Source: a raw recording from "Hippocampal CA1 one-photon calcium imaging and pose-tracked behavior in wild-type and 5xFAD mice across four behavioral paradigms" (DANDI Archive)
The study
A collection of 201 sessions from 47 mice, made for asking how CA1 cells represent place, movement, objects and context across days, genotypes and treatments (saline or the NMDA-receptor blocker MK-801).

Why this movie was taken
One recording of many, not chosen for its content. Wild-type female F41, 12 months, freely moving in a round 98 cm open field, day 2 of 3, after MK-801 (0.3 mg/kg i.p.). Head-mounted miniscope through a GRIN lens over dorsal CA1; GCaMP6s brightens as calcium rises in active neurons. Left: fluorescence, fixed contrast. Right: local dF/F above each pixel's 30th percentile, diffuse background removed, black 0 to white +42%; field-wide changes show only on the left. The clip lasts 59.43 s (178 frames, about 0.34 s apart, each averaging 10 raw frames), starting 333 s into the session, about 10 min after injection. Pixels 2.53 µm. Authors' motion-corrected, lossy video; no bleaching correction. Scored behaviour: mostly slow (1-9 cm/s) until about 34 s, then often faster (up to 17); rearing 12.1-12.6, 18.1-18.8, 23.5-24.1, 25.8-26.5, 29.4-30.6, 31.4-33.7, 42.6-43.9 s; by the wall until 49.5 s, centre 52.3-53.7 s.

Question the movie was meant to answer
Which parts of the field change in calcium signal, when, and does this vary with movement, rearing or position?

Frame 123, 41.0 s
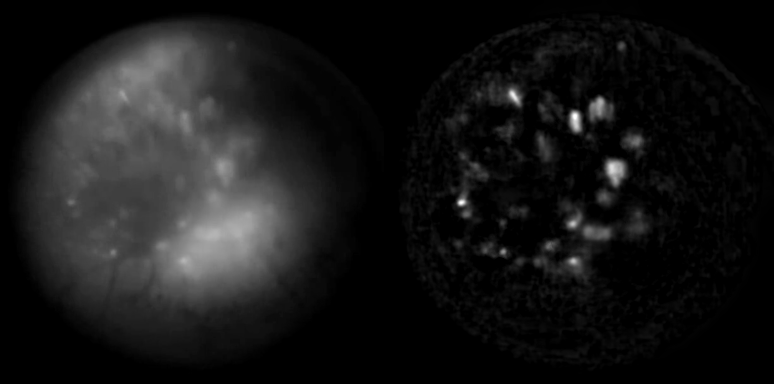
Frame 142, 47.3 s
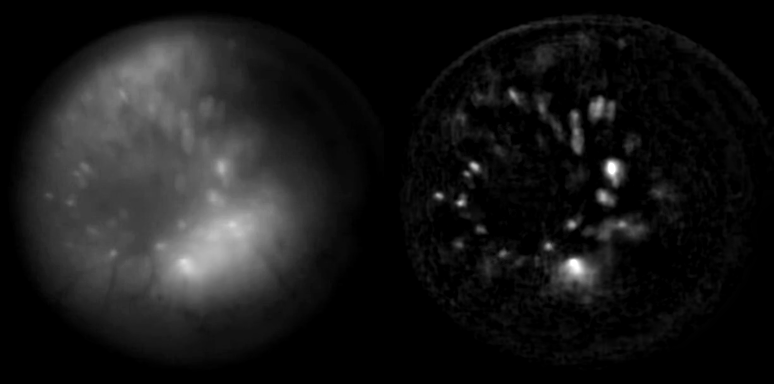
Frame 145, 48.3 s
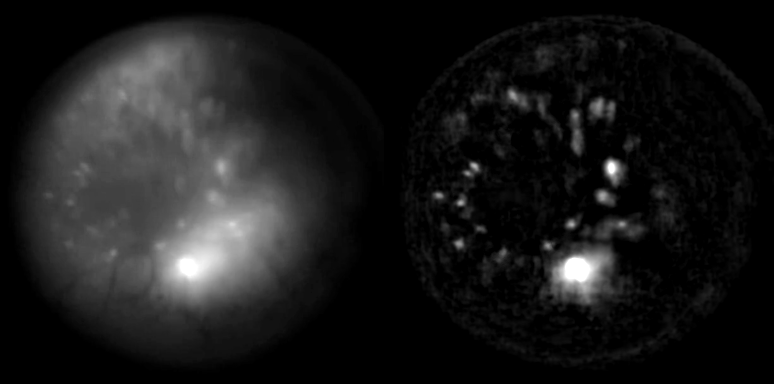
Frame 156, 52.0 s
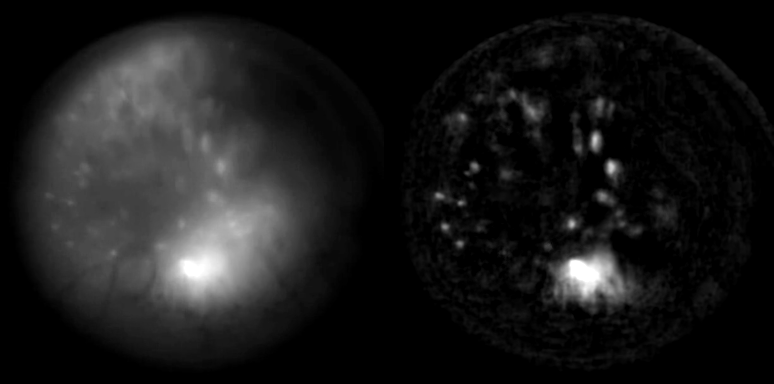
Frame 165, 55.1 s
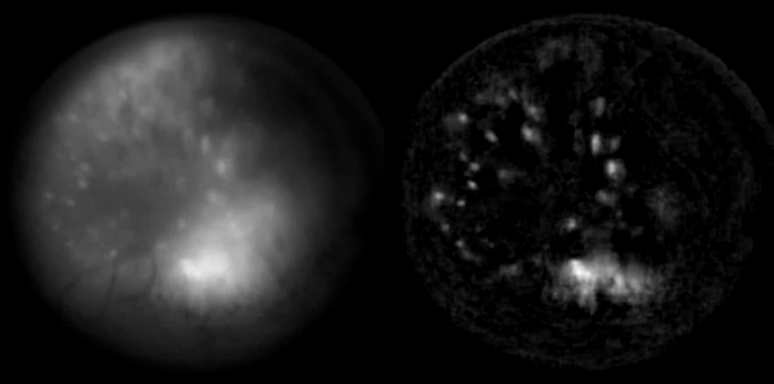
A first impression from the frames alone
A small, already active source sits at the core before the large event ignites, and the event spreads to one side only. Seen: a compact, soma-sized source glows at the later core from about 40.6 s, roughly 6 s before the large event swells around it (46-48 s). The calcium signal then extends along one flank. The opposite edge stays sharp, and a small tip remains at the original site to at least 57 s while the flank lobe peaks. Inference: one cell or tight cluster may act as the initiation site of a slow local calcium wave, with something limiting spread the other way, such as a vessel, the expression boundary or a circuit asymmetry. Alternatively, unrelated neighbours fired in sequence, or glia joined. Neither the 6 s lead nor the persistent one-sided edge was brought together in the notes. Known: slow local waves occur in CA1 with viral GCaMP, but a visible initiating source would be informative about how they start.

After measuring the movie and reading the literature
A lit cell beside a slow calcium wave
In one mouse's hippocampus a small spot lit up about ten seconds before a slow patch of calcium signal flared beside it and shifted to one side, but two other flares in the same mouse (0 of 2) showed no such spot beforehand, so there is no good evidence that the spot started the flare.

Untested first: whether the small source causes the event. That needs the full raw sessions or a perturbation. No saline or drug-naive movie was examined.

In the brightest CA1 patch of mouse F41, a slow calcium event begins at about 47 s. A small source, 18 x 26 µm, is real, stays in place and switches on at 36.6 s, so it leads by about 10 s. The first faint rise peaks about 8 µm from it, but from 47.0 s the event's centre is 27-29 µm away, even with the source fitted separately.

Other beginnings speak against a required starter. 0 of 2 other events, one earlier in this movie and one the next day, had a compact source within 35 µm. The same source added artificially at half strength would have been seen easily; a strongly blurred one would not. The earlier event may continue a glow already present at 0 s, leaving one clean independent start. The source's site was silent in the next-day event. In this movie 8 compact sources were active in the patch, and a wave arose beside 1, though it was the strongest. Chance closeness is 10-25%.

The patch does shift to one side, about 116 µm in 12 s, its leading half-rise moving at about 13 µm/s. The opposite edge is not a fixed barrier: growth is near-symmetric at first and that edge later retreats. The next-day event drifts in another direction. Lobes lighting in turn and a moving front could not be told apart; a simulated moving bump fits fixed maps as well as the data do.

Could processing produce it? Averaging ten raw frames limits timing to 0.34 s, too little to create a 10 s lead. Lossy compression and one-photon blur limit position and could hide a deep starter. Shift is at most 0.3 px at the event. Display clipping affects the peak more than the onset. The excerpt is one minute per session, so three beginnings are all there is, and what preceded 0 s is unseen.

The nearest paper opened, PMC11265795, reports slow confined CA1 microwaves after AAV indicator expression at 5-25 µm/s. Speed and titre fit; size here is smaller, and promoter and optics differ. Expression as cause is inferred. What is left as new is a one-photon CAG-GCaMP6s example recurring in one patch on two days. Nothing comparable appeared in 0 of 4 other mice. The F41 event the next day shows that acute MK-801 is not required; a lasting effect is untested.

Conclusion: a known kind of event beside a cell already active, in one mouse; initiation by that cell is not supported.

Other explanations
(a) The source ignites this wave: about 12%. For: 10 s lead, nearest and strongest source, brightens at ignition. Against: 0 of 2 other events show one; 1 of 8 active sources had a wave beside it; 27-29 µm offset; a source lies within 29 µm of a random bright point 10-25% of the time.
(b) Lobes firing in sequence rather than a moving front: open, about 40%, compatible with the main account. Two or three fixed maps explain 98.5-99.7%, but a simulated moving bump is fitted equally well (98.6-99.95%), so that test says nothing. For: late lobe resembles the glow at 0 s (map r 0.89), clustered peak times. Against: graded half-rise over x 220-250.
(c) Barrier at a vessel or expression edge: about 10%. A vessel and a baseline fall lie to the west, but onset is near-symmetric and the west edge retreats. The next-day event drifts down and slightly left, x 230 to 222.
(d) MK-801: acute action is not required (next-day event), but that mouse had MK-801 a day before and no drug-naive movie was seen; a contribution is untested, about 10%.
(e) Glia: CAG is not neuron-specific; about 10%, untested.
(f) Seizure-like wave or spreading depolarisation: about 5%; confined, mouse keeps moving, no electrical recording.
(g) Artefact of motion or processing: under 2%.

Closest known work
PMC11265795 (opened, passages), nearest: CA1 Ca2+ microwaves after AAV indicator expression, slow, confined, plateau-like, 5-25 µm/s, 200-300 µm, titre dependent. Differs: synapsin promoter, two-photon; passages read describe no initiating cell. What is left as new: a one-photon, CAG-GCaMP6s example recurring in one patch on two days, with one active cell beside one of three beginnings.
PMC4770289 (opened, passages): one-photon CA1 calcium waves after kainate, global and preceded by flashes; differs in drug and scale.
PMC10809036 (opened, passages): cortical seizure fronts and terminal waves.
PMC12405281 (opened, passages): 5xFAD CA1 miniscope study; no such waves in passages read.
PMC10998915, PMC5604087 (not opened; openings only): GCaMP-linked aberrant activity.

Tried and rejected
Factorising into fixed maps to tell lobes from a front: rejected as uninformative, since a simulated moving bump fits as well. Motion: at most 0.7 px overall, 0.3 px at the event. Right-panel processing: all measures were made on the left panel. dF/F edge positions dropped in favour of raw ones because dim tissue below inflates them. First session alignment failed, replaced by grid search. The count of 31 sources switching on is selection-biased: sources were chosen for being brighter late, and onset was searched only after 33.6 s; it is context, not a test.

